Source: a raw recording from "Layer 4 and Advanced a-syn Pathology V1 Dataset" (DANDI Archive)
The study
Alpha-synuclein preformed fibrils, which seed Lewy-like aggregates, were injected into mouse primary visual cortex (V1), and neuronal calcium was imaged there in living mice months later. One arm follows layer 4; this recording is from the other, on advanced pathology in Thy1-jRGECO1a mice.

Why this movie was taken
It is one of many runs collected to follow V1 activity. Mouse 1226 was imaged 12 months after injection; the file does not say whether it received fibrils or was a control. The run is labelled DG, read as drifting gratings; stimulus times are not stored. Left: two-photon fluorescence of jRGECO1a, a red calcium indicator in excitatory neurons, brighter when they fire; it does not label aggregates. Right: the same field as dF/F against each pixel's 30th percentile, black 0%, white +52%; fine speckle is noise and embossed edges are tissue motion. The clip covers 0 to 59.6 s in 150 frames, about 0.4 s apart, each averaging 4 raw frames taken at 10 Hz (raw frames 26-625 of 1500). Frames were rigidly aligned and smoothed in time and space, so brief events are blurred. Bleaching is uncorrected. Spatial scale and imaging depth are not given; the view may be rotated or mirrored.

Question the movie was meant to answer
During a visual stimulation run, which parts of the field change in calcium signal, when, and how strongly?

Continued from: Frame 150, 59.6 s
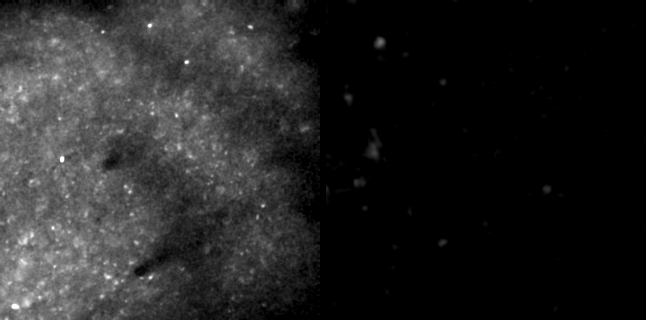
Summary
In mouse V1, excitatory neurons fire, calcium enters and jRGECO1a brightens; somata report individual cells and neuropil pools many dendrites and axons. Here activity was sparse, kept changing hands, and from about 10 s onward followed a rhythm of about 4 s. At 0.0 s about five somata were at the ceiling over raised neuropil; most faded within about a second, while a field-edge neuron stayed strongly active until about 9 s. Neuropil beyond the vessels rose from 6.8 s and peaked near 8.4 s. Upper-field neuropil then rose, relative to the lower field, thirteen times between 10.4 and 58.4 s, every 3.6-4.4 s (mean 4.0 s), with the clearest waves at 14.4, 22.4, 30.4, 46.0 and 50.8 s. Rises in the band or lower field often fell between these. A neuron at the band's vessel-side margin peaked about every 4 s from 10.8 to 42.4 s, strongly in some cycles and weakly in others, and the early edge neuron fired again at 17.6, 25.6, 37.4, 41.6 and 45.6 s. A band cluster fired at 47.6-48.0 s and lower-field cells at 50.8 s. By 59.6 s only weak spots remained. Overall fluorescence fell across the clip, so bleaching or focus drift probably raised the apparent early background and deepened the final quiet.

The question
The movie answers this in good part. Where and when are fairly clear: compact somata changed most, usually for one to a few seconds, in the band, along its vessel-side margin, and across the vessels (0.0, 11.2, 26.4, 46.0 s). Neuropil changed more modestly and regionally, in the band near 8.4 s and in the upper field in repeated 4 s waves. How strongly is partly bounded: many somata exceeded +52%, where the dF/F display clips; in the fluorescence itself the margin neuron roughly doubled at 14.8 s and the edge neuron rose by at least 80% early on. Weaker values depend on drift, motion and a baseline taken from the same run. A spot beside the upper vessel is probably a soma, since it returned with the margin neuron under opposite tissue displacements; its close neighbours are less certain. The 4.0 s period also dominates three other grating runs at 12 months, including one of this mouse, is weak in this mouse's run at 13 months, and is absent from a spontaneous run of another mouse. So the rhythm is most likely stimulus-driven, although no single response can be assigned to a given grating. Without treatment or aggregate labels, nothing can be assigned to pathology.

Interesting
1. Upper-field neuropil and many somata recur every 4 s, while band and lower-field rises often fall between. Different territories may respond to different phases or places of a cycling stimulus, with tuning deciding which cells fire strongly each time. In mouse V1, neuropil responses to gratings are more reliable than those of neighbouring somata (PMC5519560), which fits waves that recur even when the margin neuron fires weakly. I am confident of the rhythm and fairly confident it is stimulus-locked. Aligning it to stimulus times, and comparing gray-screen runs in the same cells, would test this.

2. Upper-field waves often accompany margin-neuron activity, yet that cell clipped at 42.4 s almost without a surge, returned after only about 3 s at 45.2 s, and fell silent after 49 s. Its drive may combine regional input with private input or tuning. Confidence is low to moderate. Residual tissue shifts were under about half a pixel and did not follow the waves overall. Neuropil subtraction, and pupil and running records, would help.

3. A few points stay bright throughout but show little local change beyond embossing (0.0 to 59.6 s). jRGECO1a is known to accumulate in lysosomes in mouse V1 (PMC4846379) and in Thy1 lines (PMC6181368), so lysosomal indicator is the leading explanation and needs no pathology; lipofuscin is possible at this age. I am fairly sure they are not clearly firing, but unsure of their identity. Emission spectra, unlabelled age-matched mice, and histology for lysosomes and phosphorylated alpha-synuclein would discriminate.

